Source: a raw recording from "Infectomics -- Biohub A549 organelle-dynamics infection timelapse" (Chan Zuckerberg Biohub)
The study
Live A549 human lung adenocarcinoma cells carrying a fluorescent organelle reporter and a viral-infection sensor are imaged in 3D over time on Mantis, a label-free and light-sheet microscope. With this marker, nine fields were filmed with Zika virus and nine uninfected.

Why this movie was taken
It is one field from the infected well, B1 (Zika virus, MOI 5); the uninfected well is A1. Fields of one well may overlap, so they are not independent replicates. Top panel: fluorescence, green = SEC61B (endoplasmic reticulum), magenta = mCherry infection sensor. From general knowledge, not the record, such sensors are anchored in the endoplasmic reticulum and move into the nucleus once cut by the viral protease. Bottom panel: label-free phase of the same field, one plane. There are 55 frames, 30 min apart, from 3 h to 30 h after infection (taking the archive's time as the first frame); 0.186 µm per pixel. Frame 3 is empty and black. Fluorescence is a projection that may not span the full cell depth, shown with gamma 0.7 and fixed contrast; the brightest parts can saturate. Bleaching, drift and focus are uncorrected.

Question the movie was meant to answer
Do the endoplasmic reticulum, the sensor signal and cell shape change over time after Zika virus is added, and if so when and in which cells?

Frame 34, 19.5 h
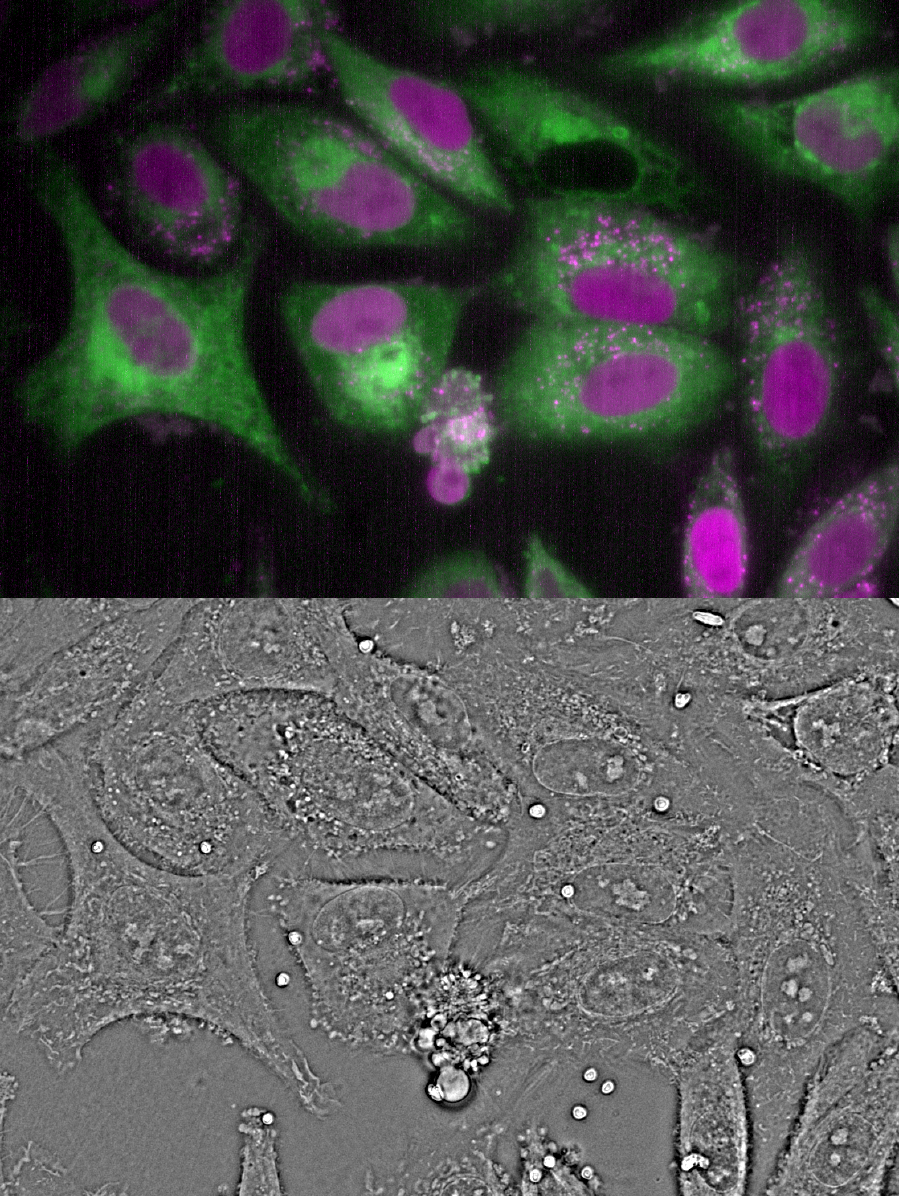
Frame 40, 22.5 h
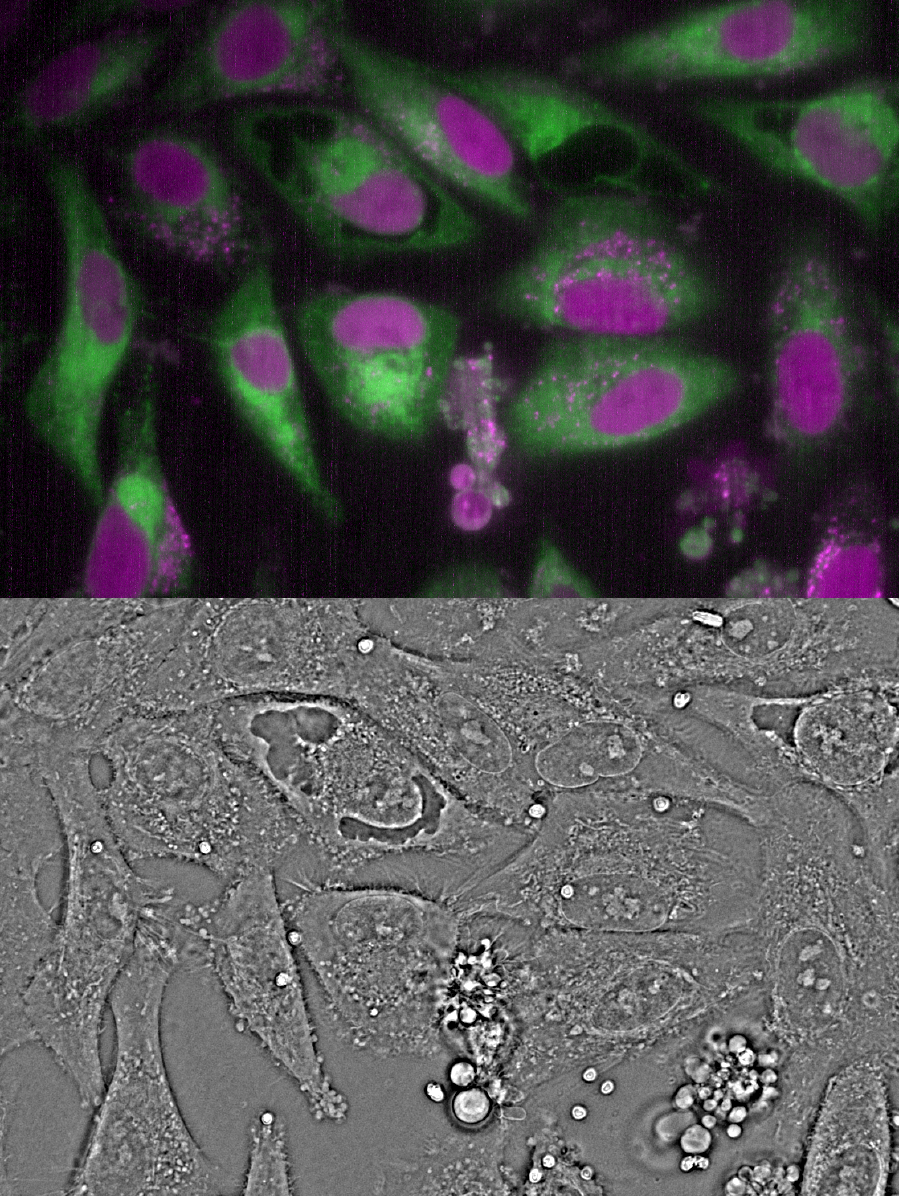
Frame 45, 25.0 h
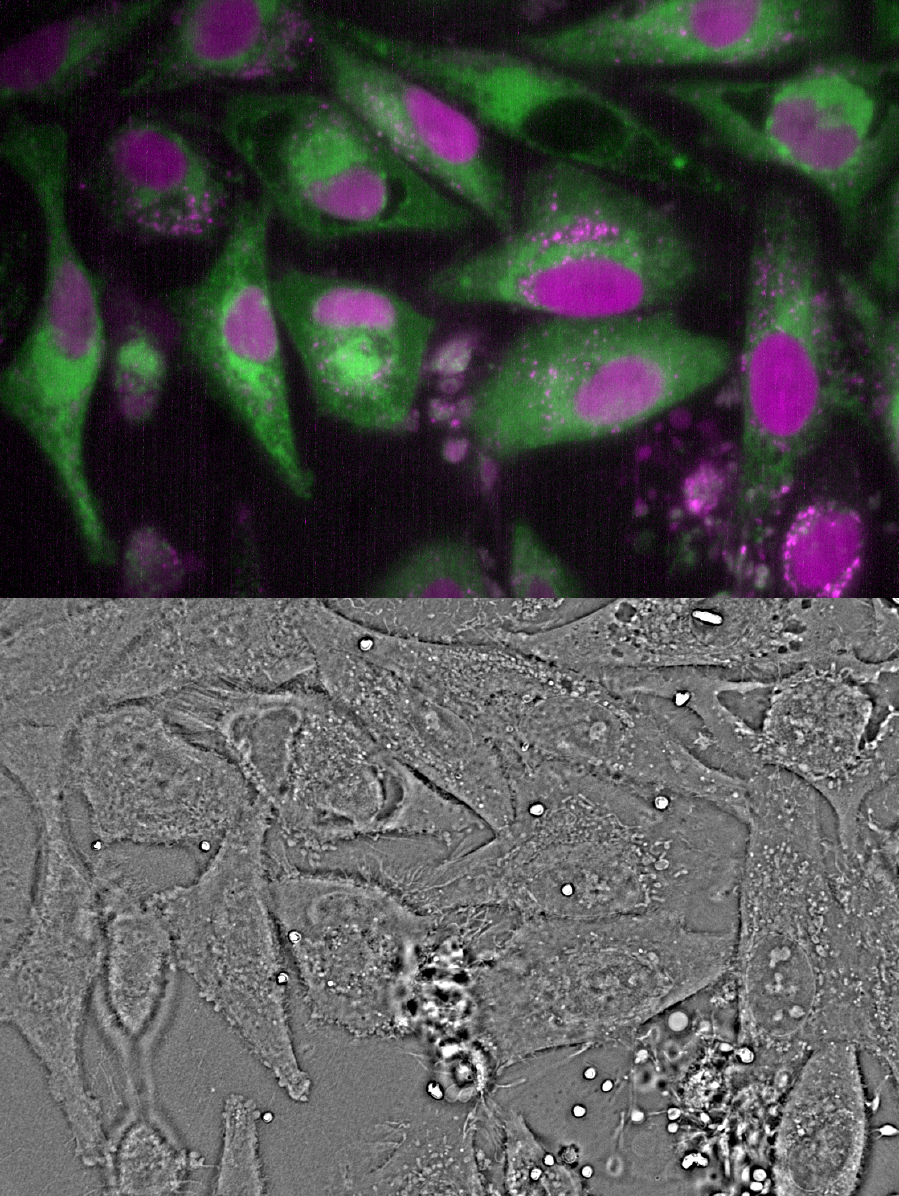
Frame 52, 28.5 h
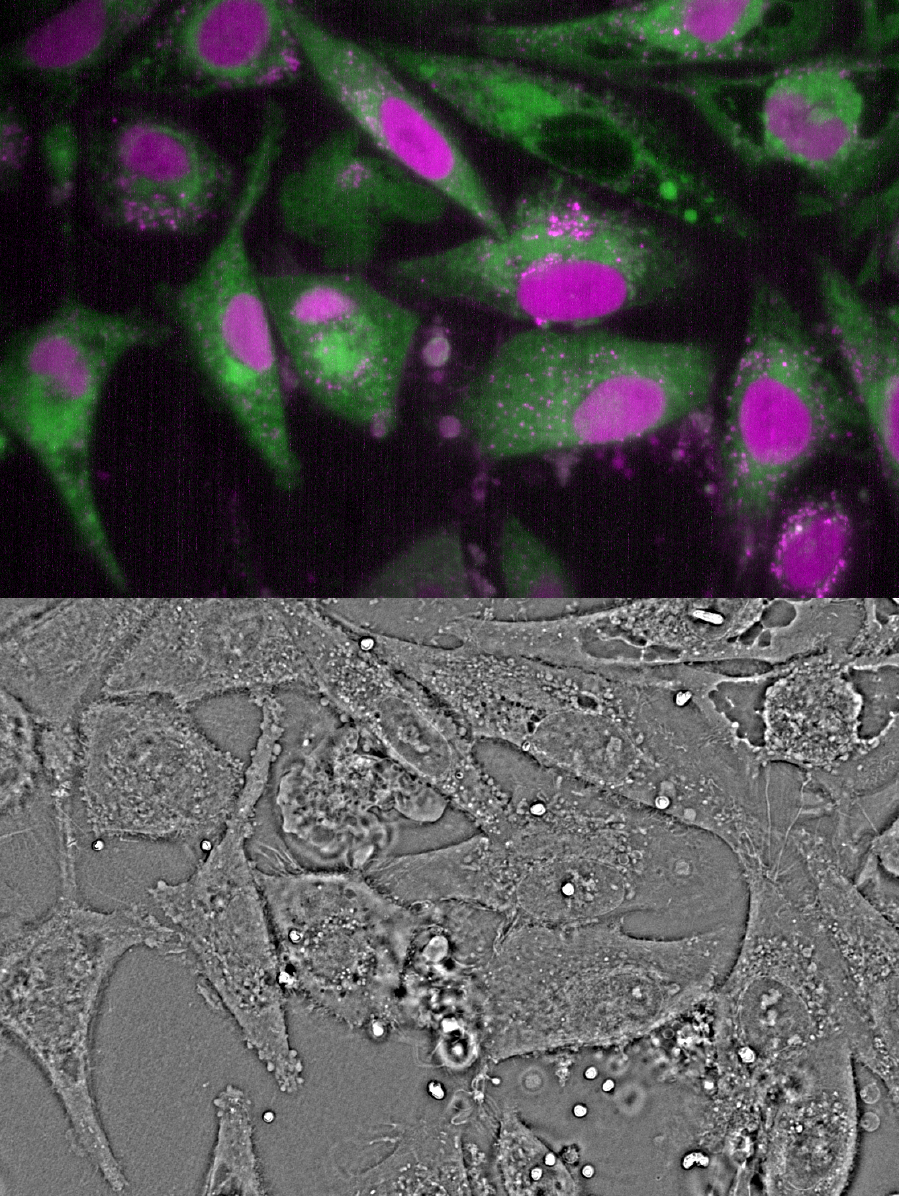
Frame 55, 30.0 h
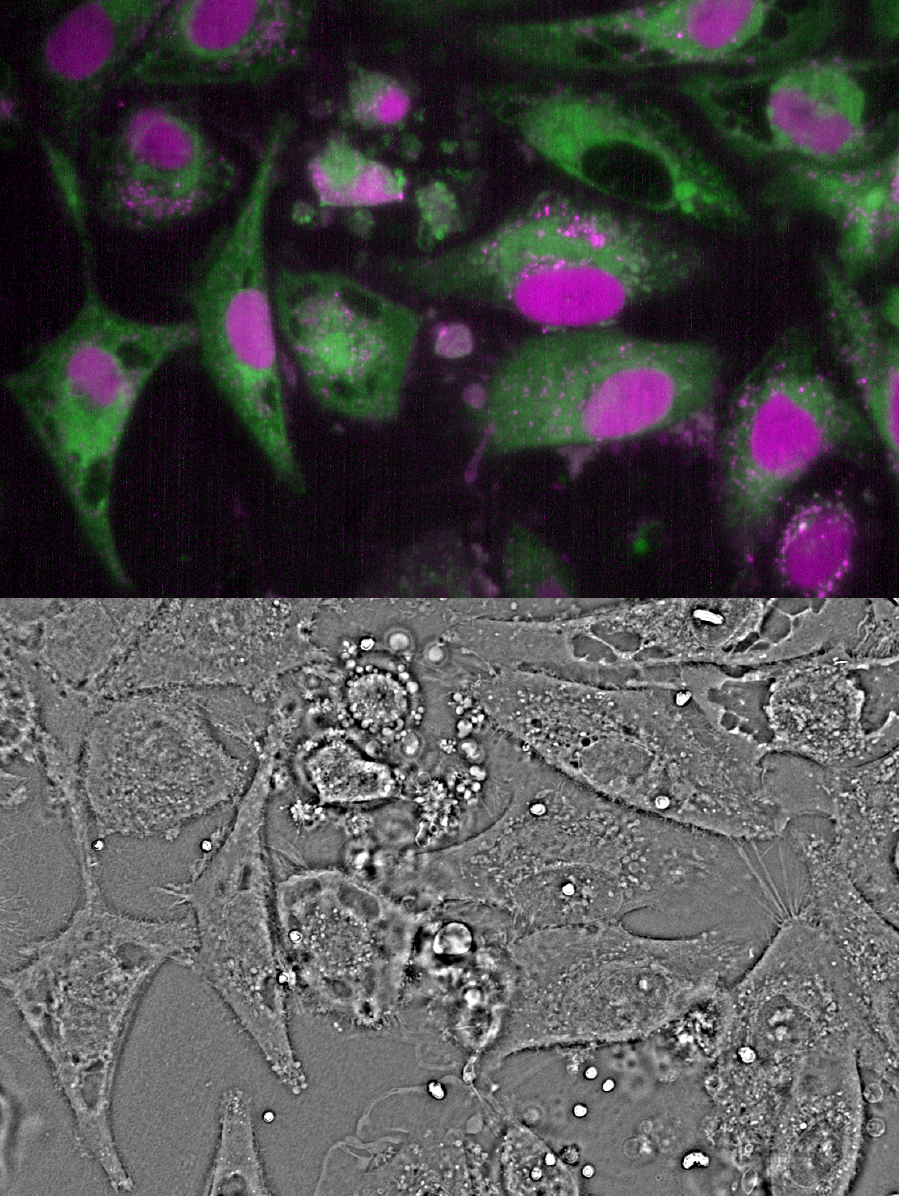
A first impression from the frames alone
Deaths cluster among touching cells within about an hour. Seen: the spindle cell's neighbour blebs by 21.5 h and the spindle cell by 22 h. Later the vacuolated cell collapses at 28.5 h, the adjoining slender cell is blebbing by 29.5 h, and the leaf-shaped cell on the other side loses nuclear mCherry from 29 h. Cells elsewhere with equally bright nuclei, such as the central and right-margin cells, survive. The morphologies differ (collapse beside blebbing), so this is not just one shared programme. Inference: a dying cell may trigger primed infected neighbours, through released contents, loss of contact tension or death ligands. Similar infection age, local phototoxicity or chance could also explain so few events.

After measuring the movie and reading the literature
Neighbouring death pairs, chain reaction not shown
In one film of Zika-infected lung cells, two pairs of neighbouring cells die within an hour of each other, but outside that film only 1 of 34 near neighbours of a dying cell died within the hour, no clear excess, so whether one death triggers the next is unproven.

Two tests the claim needs are missing: matching cells by time since sensor release, and any intervention that shows cause. The statistics that could be run depend heavily on the movie in which the pattern was first noticed.

The events are real. The spindle cell's right neighbour is whole at 21.0 h and blebbing at 21.5 h; the spindle cell follows at 22.0 h. The vacuolated cell collapses at 28.5 h and the slender cell beside it blebs at 29.5 h. The leaf cell's nuclear mCherry falls from 0.70 to 0.39 between 28.5 and 29 h, while reference nuclei stay nearly flat. Phase and fluorescence agree, so neither the projection nor bleaching made these events. The 30-min interval limits the order to one frame, and the projection and single phase plane cannot prove contact.

I catalogued 25 clear deaths in five infected fields by eye. Three pairs lie within 28 µm and 1 h, where 0.93 are expected if death times are shuffled within fields (p=0.046). Two of the three are in the discovery movie; the other four fields give one pair against 0.55 (p=0.48). At 37 µm the pooled result fades (p=0.10). Counting neighbours at risk within 28 µm, 3 of 36 near cells and 4 of 281 far cells died in the following hour (p=0.034). Outside the main movie it is 1 of 28 against 4 of 211 (p=0.47).

One result goes against my reading. When each death is reassigned to cells of similar nuclear sensor brightness, the excess at 28 µm remains: 4 pairs within 1.5 h against 0.72 (p=0.002). Without the main movie it is 2 against 0.42 (p=0.06). An earlier count of mine was also too hostile, because it dropped a pair at the end of one movie; it is corrected here. A short-range effect is therefore unproven, not excluded.

Counter-examples are plain. A cell directly beside the first dying neighbour survives the remaining 8 h. The leaf cell lay against a cell that burst at 17 h and held its nuclear signal for 11 h. In another field, cells about 89 µm apart died in the same frame.

The likeliest reading is independent death at a similar infection stage; a shared local cause and triggering remain possible. All fields come from one well, so the statement reaches no further than these 25 deaths.

No source paper exists. The nearest study I opened, PMC5850402, argues that death in Zika-infected A549 cells is cell-autonomous. Neighbour spread is known for ferroptosis (PMC11947162). Neighbour timing among Zika-infected cells was not found in a limited search.

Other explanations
1. A dying cell triggers an infected neighbour (released contents, lost tension, death ligand). About 20%. For: positive pooled tests at 28 µm and the sensor-brightness-matched null; debris of the neighbour is pressed against the spindle cell at frame 38. Against: no clear excess outside the main movie, long survival of direct neighbours. Cause untested: no perturbation, caspase marker or laser ablation.
2. Shared local cause: sister cells, local density or a local infection focus. About 15%. Would give the same pairs without signalling. Lineage and time since sensor release were not measured; brightness is only a proxy.
3. Phototoxicity as sole cause: about 3%. The uninfected field opened showed no clear deaths; infection could sensitise cells.
4. Focus, bleaching or projection artefact: under 2%. Phase and fluorescence agree and reference nuclei stay nearly flat.

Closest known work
Nearest opened: PMC5850402 (passages). A549 cells with a protease-cleaved nuclear Zika reporter, filmed every 10 min. Same: cell line, sensor principle, death scored by morphology. Over 50% of reporter-positive cells died within 16 h of translocation; under 10% of uninfected cells died by 40 h; authors argue death is cell-autonomous. Differs: no neighbour timing among infected cells in the passages read.
PMC11947162 (passages): light-induced ferroptosis spreads to adjacent cells at about one cell diameter and is described as specific to ferroptosis, with light-induced apoptosis tested for comparison. Same: distance-based test of neighbour death. Differs: no virus.
PMC7349056 (passages): Zika-infected A549 cells lacking RIG-I show shrinkage and blebbing; population data, no spatial analysis in the passages read.
PMC11639682 (abstract only): ferroptotic waves at about 5.5 µm/min; no virus.
PMC5156923 (abstract only): hepatitis C virus, apoptosis and pyroptosis in infected and bystander cells.
Left as new, if it held: timing of death between neighbouring infected cells in Zika infection.

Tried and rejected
My first hazard count gave 0 of 30 near deaths without the main movie because it dropped deaths close to the last frame, including the one adjacent pair in field_B_1_000001. A check keeps truncated windows and gives 1 of 34; it replaces the earlier figure and is less hostile to triggering.
Distances of 150, 170, 200 and 250 px and windows of 1, 1.5 and 2 h were tried, with and without ambiguous deaths (29 liberal); p-values are uncorrected and hazards reuse the same cells, so they are not independent. Brightness matching found a nucleus for 18 of 25 deaths; the other 7 were held in place. Automated phase variance was not usable as a death counter: it also rises in the uninfected field. Phase registration locked onto fixed dirt at zero shift; the green channel was used instead. Dividing cells were excluded. Nuclear brightness did not rank dying cells consistently (1 of 15 to 14 of 18). Not done: matching by sensor-release time, lineage, blind scoring, manual correction of nuclei.

